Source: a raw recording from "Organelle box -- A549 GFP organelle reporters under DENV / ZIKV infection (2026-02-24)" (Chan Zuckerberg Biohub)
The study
Live human A549 lung adenocarcinoma cells, each well carrying one GFP-tagged organelle marker (MAP4, TOMM70, VPS35, ATG101, RAB11A or PEX3), were imaged in 3D every 6 hours on a spinning-disk confocal. There were two uninfected wells, one with Dengue virus and one with Zika virus per marker.

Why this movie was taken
It is one uninfected control field (well A3) of the VPS35 set, which has 17 control, 9 Dengue and 9 Zika fields; nobody chose it for what it shows. Left: GFP-tagged VPS35, a marker for retromer / endosomes, as a maximum projection that may not span the whole cell depth, reduced in size, gamma 0.7, brightest parts possibly saturated. Right: label-free phase, one plane. Scale 0.352 µm per pixel. Only four frames, at 0, 6, 12 and 18 h after the first; in infected wells filming began a few hours after virus was added. Cells can move, divide or detach unseen between frames. Bleaching, drift and focus are not corrected. Machine-predicted nucleus and membrane channels are not shown. Fields of one well may overlap and are not independent replicates.

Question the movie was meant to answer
How do VPS35-GFP distribution and brightness, and the cells' shape and number, compare over 18 h without virus, as a reference for the infected wells?

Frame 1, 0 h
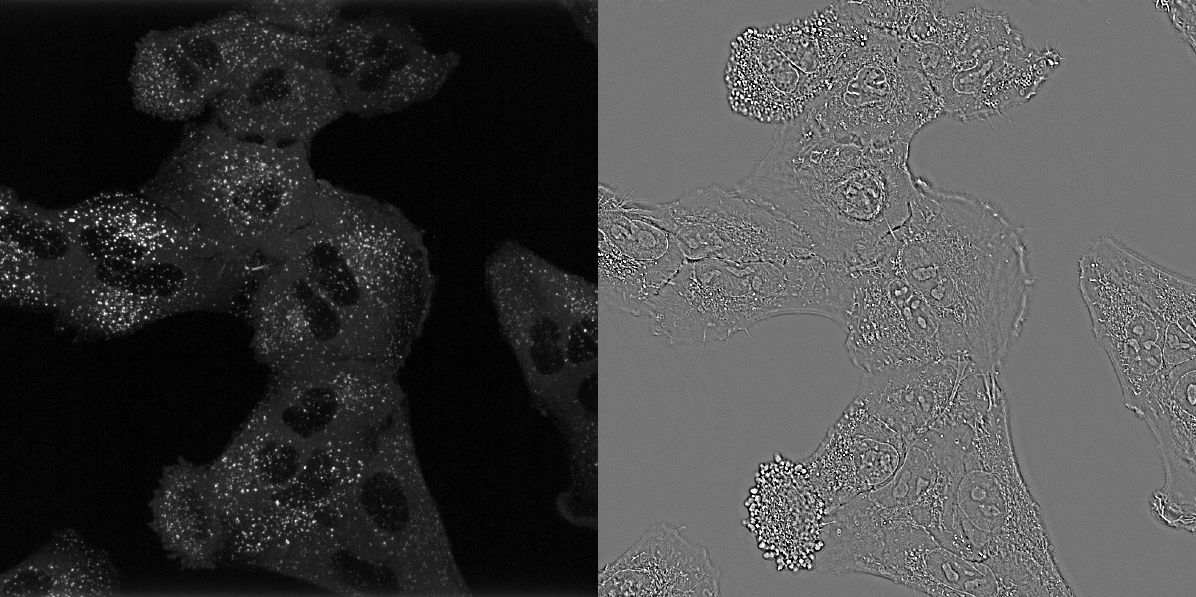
VPS35 is the core of retromer, a cytosolic complex known from other work to be recruited to endosomes by RAB7 and SNX3 [PMC6031384]. There it helps sort cargo away from lysosomal degradation, back to the trans-Golgi or plasma membrane. VPS35-GFP therefore reports two pools, retromer on endosomes and retromer free in the cytosol, and the balance reflects recruitment. Dengue and Zika viruses enter through endosomes and remodel ER membranes, so the infected wells ask whether infection alters this distribution; these uninfected cells show how much it varies on its own.

At the start, the A549 cells form a loose, partly joined island with open substrate to spread into, and one central cell extends a broad, thin lamella over it. Most endosomes carry retromer as discrete puncta above a dim cytosolic haze. The nuclei exclude the haze, and puncta over them probably lie above or below in the projection. Puncta crowd beside the nuclei in some cells, as expected if dynein gathers endosomes near the centrosome, but scatter in others. Brightness already differs between neighbours, perhaps through expression or endosome load.

Phase-dense beads cover cells at two places on the island's margin. The upper place holds two nuclei pressed together along a sharp line, as in recently divided sisters, though a binucleate cell could look similar. The lower is a compact cell with only faint nuclear exclusion. Blebs are known from spreading, cytokinesis and apoptosis [PMC6391022], so respreading after division, stress or early death could each explain the beads.

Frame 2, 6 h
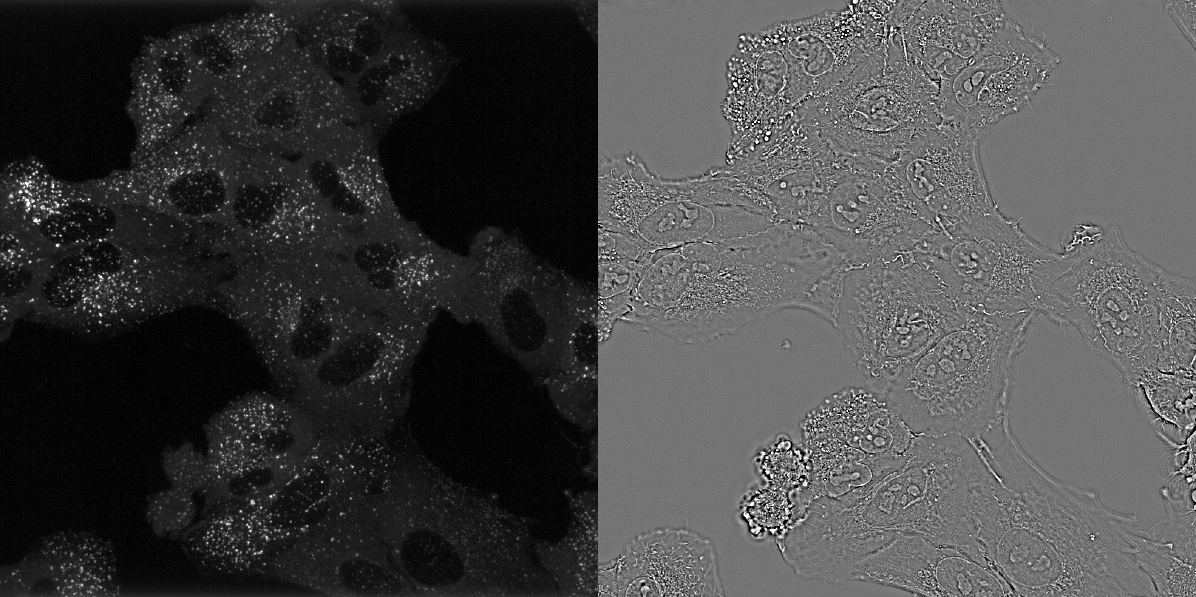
The island closes its gaps as its cells spread and crowd together. The central group holds more nuclei than before, probably through unseen division, movement inward or both, and the broad lamella has given way to a margin joined to the neighbouring cell on its open side. Retromer stays on discrete endosomes over a similar cytosolic haze, so recruitment shows no obvious shift. In several central cells the puncta now gather in a patch on one side of the nucleus, fitting dynein-driven clustering near the centrosome, although the centrosome is unmarked.

The two beaded places diverge. Where the lower compact cell lay there are now two rounded, beaded bodies of similar size, each about 14 µm across and touching at a waist. Their cytosolic haze is somewhat dimmer than their neighbours', their puncta are sparse and scattered, and neither shows a clear nuclear void. A cell in or just after cytokinesis would look like this, since blebbing occurs then too; a dying cell breaking up is the alternative, and one frame cannot choose. At the upper place the two nuclei have moved apart, the cells have flattened and the beads are fewer. Beading there accompanies recovery and spreading, so it does not by itself mark death.

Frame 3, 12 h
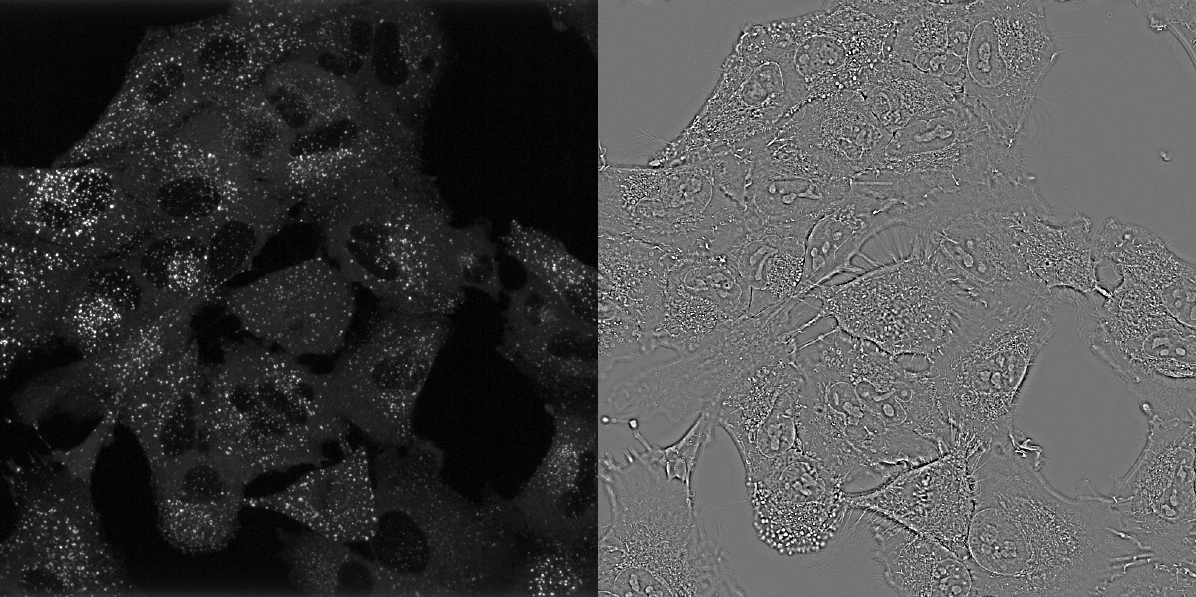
The island is remodelling rather than simply closing, and at least two of its cells now look mitotic. One is an angular central cell, the other a triangular cell near the lower margin. Both have drawn in their edges and are tethered by thin strands, probably retraction fibres, like those left when cells loosen their adhesions on entering mitosis [PMC9106588]. The cytosolic haze fills their centres almost evenly, whereas interphase nuclei hold only about 0.4 of the surrounding level, and no nuclear outline is clear. In the triangular cell a narrow, faintly VPS35-poor band coincides with phase-dense bodies in an otherwise organelle-poor zone, as expected of condensed chromosomes gathering on a spindle. The angular cell has a smaller patch of this kind. A missing envelope is therefore probable, though DNA is unmarked and contraction alone is not excluded. Both keep retromer on puncta scattered through the cell, with no perinuclear patch.

Elsewhere cells extend into the open substrate between the left and central groups, and small gaps open within the centre, partly around the contracting angular cell. Recruitment again shows no obvious shift. Endosomes form especially compact patches against the nuclei of two left-central cells, while neighbours keep theirs scattered, so clustering varies without virus, perhaps with polarity or cell cycle.

The upper beaded cells have spread outward with still fewer beads. Where the rounded bodies lay, a bead-covered cell now has a nucleus and distinct puncta, beside another nucleated cell. They could be respread sisters, or neighbours that moved in after the bodies detached.

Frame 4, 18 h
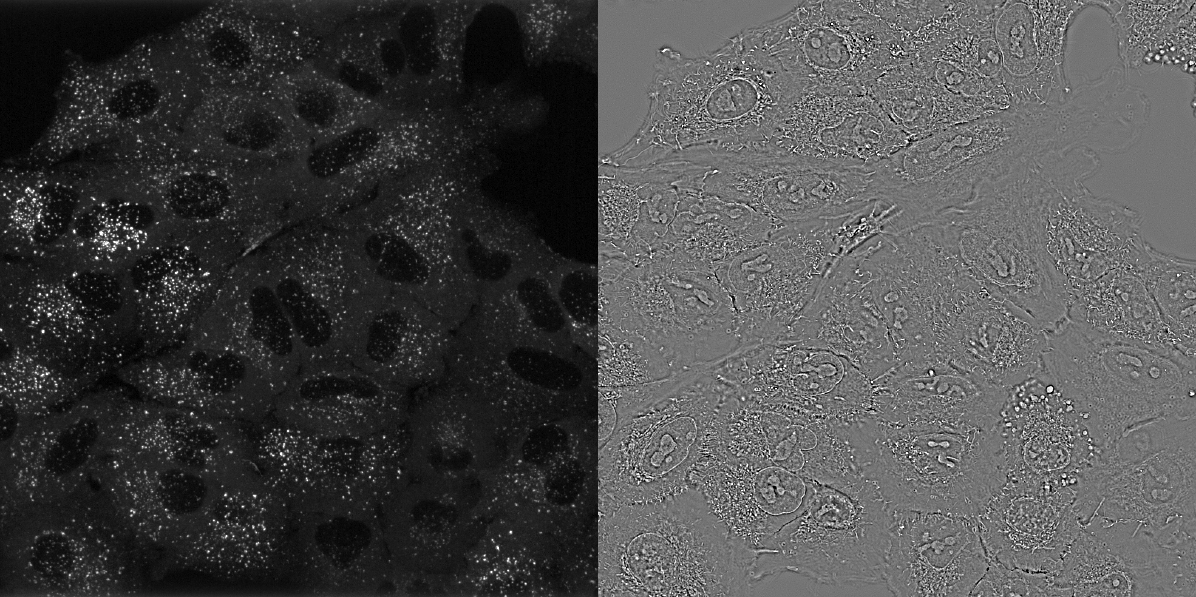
The A549 cells have knitted the island into a nearly continuous sheet. They fill the central gaps and most of the open substrate between groups, leaving bare areas mainly along the upper margins, where a thin lamella still spreads. About 36 nuclei are in view against 28 six hours earlier, so division, inward movement or both accompany spreading.

Two elongated, parallel nuclei now lie near where the angular cell was. A thin seam runs between them, and each has its own endosomes gathered on its outer side, an arrangement that favours two cells over one binucleate cell. They could be the angular cell's daughters, but a neighbouring pair could have moved there instead.

Retromer remains on discrete endosomes, which in more cells gather loosely beside the nucleus. Centrosomal clustering in flattened, crowded cells could explain this, while other cells keep their puncta scattered. The nuclei look more sharply excluded, perhaps because less cytoplasm overlies them, though focus could contribute.

The cell now where the beaded lower cell lay lacks beads, and the upper beaded cells have flattened and lost most of theirs. Another beaded cell, with a nucleus and fine, weak puncta, appears farther right, directly beside a cell with similarly fine, weak puncta. They may be recent sisters, which would again tie beading to respreading, but their origin is unseen.

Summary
Retromer cycles between cytosol and endosome membranes, where VPS35 helps rescue cargo from lysosomal degradation. Throughout 0-18 h, these uninfected A549 cells keep VPS35-GFP on discrete endosomes over a dim cytosolic haze; puncta hold a steady 18-19% of the signal, so recruitment shows no wholesale change. Where the endosomes sit does vary: they gather beside some nuclei at 0 h, in several central cells at 6 h, most compactly in left-central cells at 12 h, and more loosely in more cells at 18 h. Dynein-driven transport toward the centrosome is a probable cause, though neither is marked.

Meanwhile the cells turn a loose island into a nearly continuous sheet. They close gaps by 6 h, open small ones within the centre at 12 h, and fill most of the field by 18 h. Two contracted cells at 12 h, tethered by probable retraction fibres and lacking nuclear exclusion, are probably mitotic, and two rounded, beaded bodies at 6 h may be a cell completing division or a dying one. Division therefore probably adds nuclei, alongside any inward movement, but no cell is followed from mother to daughters and no death is resolved.

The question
The movie answers partly. All four frames show VPS35 remaining punctate, while its clustering and brightness differ between neighbours; more than half of the brightest puncta lie among the left-hand cells at every time. The median cytosolic haze falls by roughly a tenth over 18 h, about as in two other control fields. Thinner, more spread cells, bleaching or focus could each cause this; saturation touches only a tiny fraction of the field. From 0 to 18 h, cells go from separated groups covering about half the field to a crowded sheet covering over 80%, and nuclei counted by eye rise from about 21 to 36, but six-hour gaps hide how many were born here and how many arrived. Infected wells should therefore be compared at matched time and density, since clustering, beading and rounding occur without virus. One field cannot define the normal range or any viral effect.

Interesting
1. Endosomes stay brightest in the left-hand group at every time. These cells may be relatives sharing high VPS35-GFP expression or endosome load, or merely neighbours. I am confident of the pattern but not of kinship. Lineage tracking, with total GFP and an independent endosome stain measured per cell, would separate these.

2. Closely paired nuclei recur, notably in the central lamellar region at 0 h and near the former angular cell at 18 h. In both pairs each nucleus has endosomes on its outer side, and at 18 h a thin seam runs between them, so closely apposed daughters seem likelier than binucleate cells from failed cytokinesis. Confidence is moderate. Membrane and DNA labels, filmed every few minutes, would decide.

3. Phase-dense beads cover cells that in most cases still have nuclei and retromer puncta. At the upper margin they surround two pressed-together nuclei at 0 h, then dwindle through 18 h as those nuclei separate and the cells flatten. Beading there is probably reversible, and may be blebbing during respreading after division; vacuoles or lipid droplets remain possible. I am fairly sure of the decline, less so of the cause. Membrane and neutral-lipid dyes, a caspase reporter and faster imaging would test this.

